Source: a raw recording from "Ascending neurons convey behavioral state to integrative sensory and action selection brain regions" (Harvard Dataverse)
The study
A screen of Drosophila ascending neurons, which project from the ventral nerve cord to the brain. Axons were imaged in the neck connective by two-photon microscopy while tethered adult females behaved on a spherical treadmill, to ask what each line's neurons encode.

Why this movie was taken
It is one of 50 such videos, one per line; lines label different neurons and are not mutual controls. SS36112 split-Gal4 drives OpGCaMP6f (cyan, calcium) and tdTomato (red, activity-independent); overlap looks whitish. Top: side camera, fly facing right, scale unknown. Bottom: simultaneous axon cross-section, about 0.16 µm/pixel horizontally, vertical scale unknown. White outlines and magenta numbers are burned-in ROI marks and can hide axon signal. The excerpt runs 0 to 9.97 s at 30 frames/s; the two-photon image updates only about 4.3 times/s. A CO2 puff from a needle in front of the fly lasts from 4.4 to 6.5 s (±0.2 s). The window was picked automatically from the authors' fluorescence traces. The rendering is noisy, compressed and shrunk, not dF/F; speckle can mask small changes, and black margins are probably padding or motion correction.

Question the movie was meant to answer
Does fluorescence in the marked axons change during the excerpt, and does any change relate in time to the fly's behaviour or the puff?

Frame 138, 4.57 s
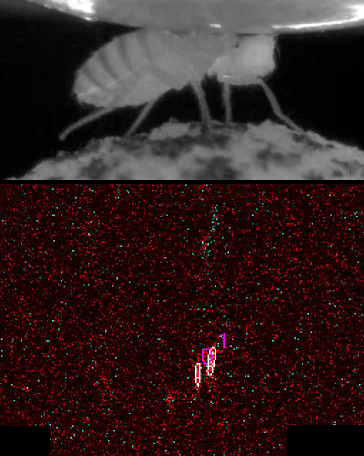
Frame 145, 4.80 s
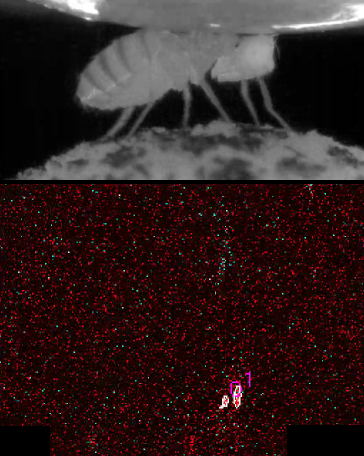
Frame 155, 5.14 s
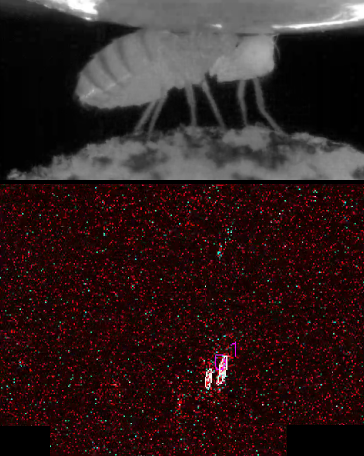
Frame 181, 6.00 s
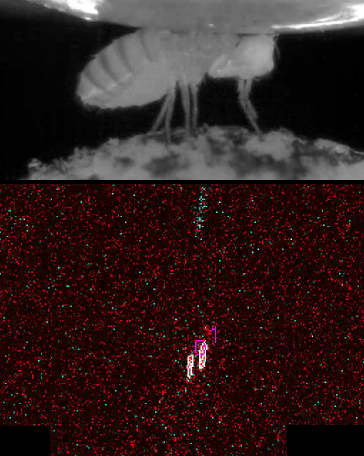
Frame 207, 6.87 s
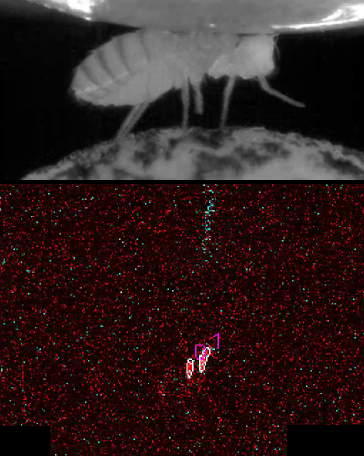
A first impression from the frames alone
The paired calcium plateau ends before the puff should end and before forward walking returns. Seen: OpGCaMP6f rises in both profiles by 5.03 s, stays high to 5.97 s, has dropped sharply by 6.20 s and is back in its earlier range by 6.67 s, while tdTomato persists. The puff should last until 6.5 s (±0.2 s), so the fall precedes even its earliest expected end. The distant OpGCaMP6f-channel streak shows no matching plateau, which argues against a global change in gain or light. That the line responds around puff or retreat may already be reported by the study. The early end is the less obvious part. Inference: firing may adapt to CO2 or airflow, or the axons may carry a backing-away state that ends with the retreat. Because GCaMP decay lags spiking, firing probably fell even earlier than 6.2 s.

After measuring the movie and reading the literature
Puff-sensing nerve fibres may quieten before puff ends
In one puff given to one fly, two nerve fibres that light up when gas is blown at it had dimmed again about 0.3 seconds before the roughly two-second puff was logged to stop, a gap close to the limits of the timing.

SS36112 labels a pair of ascending neurons that carry signals from the nerve cord to the fly's brain. The source paper already calls them puff-responsive and says that they report the gust, not CO2 and not backward walking. The narrower question is whether their calcium drops before the puff ends. Tests that would settle it (many puffs, varied lengths, a measured flow trace) could not be run: this is 1 puff in 1 fly.

Within it, 2 of 2 profiles rise at 4.80-5.03 s, stay 4-7 baseline SDs up to the 5.97 s scan, and are near baseline at 6.20 s. The left drops from a plateau; the right declines gradually first and partly returns at 6.43 s, though isolated baseline scans are as high. Steady red and an unmatched remote streak argue against a global light change.

The behaviour needs correcting. Strong backing lasts only from 4.43 to 4.70 s; the fly is nearly still at 5.5-6.2 s while calcium is high, then creeps forward from 6.23 s and walks briskly from 6.63 s. So the fall coincides, within one scan, with slow forward motion. A decaying trace of backing fits about as well as a short puff; I disfavour it on event order and the paper's analysis.

Could the excerpt, contrast or timing have produced it? I simulated puffs ending at 6.3 s or later with normal calcium decay and clipped display. Early ends fit the mean better at every shift tested. The best late model matched that advantage in 0 of 300 simulations for shifts up to 0.12 s and in about 2 of 300 at 0.23 s; the left profile alone no longer discriminates at 0.23 s (8.7%). Clipping alone is therefore a weak explanation; clipping plus a one-scan offset, or a puff ending near 6.1 s, remains possible. The window was also picked automatically from the fluorescence traces, so a typical response cannot be assumed.

The gas itself is not visible. A facial protrusion vanishes at 4.43-4.47 s and starts to return at 6.50-6.57 s. In SS28596 it is absent for 0.67 s around a 0.6 s puff, but returns 0.27 s after the plotted end; R36G04 gave no clean marker. So it supports a roughly 2 s puff in 2 of 3 puff movies, but allows an end near 6.25 s.

Decline of responses during maintained airflow is known in the mushroom body (PMC2603598). What is left as new is a possible early decline in this pair, about 50% likely; adaptation as its cause is untested. The deposited SS36112 puff traces could settle it.

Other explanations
1) Timing error alone (about 35%). Puff limits are ±0.2 s, scans 0.233 s, and the stamp of a held frame is unknown. For: late fits improve from 0.66 to 0.73 when scans are shifted by 0.23 s, and the left profile then no longer discriminates (8.7%); marker lag in SS28596 allows gas end near 6.25 s. Against: at 0.23 s the mean still favours an early end (0.7%). 
2) Display clipping alone (included above, weak by itself). Interior pixels are split between near-black and near-saturated green, but a fitted floor and ceiling did not rescue a late puff at shifts up to 0.12 s. 
3) Backing-away state (about 10%). For: backward motion convolved with calcium decay fits as well as a short puff (R2 0.74; 0.77 for a thresholded version), so this movie cannot reject it. Against: strong backing ends at 4.70 s, before the calcium peak; the paper says these cells do not encode backward walking. 
4) Suppression as forward movement resumes (about 5%). For: slow forward motion starts at 6.23 s, within one scan of the fall. Against: calcium stayed at baseline when the fly was nearly still at 2.2-2.7 s, so stillness alone does not raise it; order unresolved. 
5) Motion, focus or gain artefact as the whole cause (<3%): red steady, streak not matched. 
6) CO2-specific adaptation: disfavoured, the paper reports equal responses to air.

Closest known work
PMC10076225 (opened): same line, sensor and stimulus; reports the puff response; no early offset in the text read. PMC2603598 (opened): mushroom body calcium responses to 3 s airflow peak and decay before airflow off, except the gamma lobe; same kind of decline, but antenna-dependent brain neurons and slower (tau about 3-4 s). PMC5760620 (opened): adaptation within 5-20 ms in antennal receptor neurons; different organ and speed. PMC4023023 (search opening only). No paper on adaptation in these ascending neurons was found. Left as new: only a possible early decline in this ascending pair, in one puff.

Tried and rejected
First segmentation mixed outlines with bright axon and was replaced. Merged outlines at 2.00, 4.33 and 8.77 s leave no separate right value. Phase-correlation ball tracking failed; template matching replaced it and clips fast motion. Thin facial strands move at 4.50 s but never return by 10 s, so cannot mark puff end. Whole-panel counts in other lines show no clear puff step. R36G04 gave no clean facial marker, as legs cross the face. An initial fit preferred a 0.1 s half-life, shorter than the paper's range, so the final test used 0.2-0.6 s. That test assumes a square drive and independent scan noise, and simulated only the best late model; 0.95 s was left out because it fitted late ends worst.

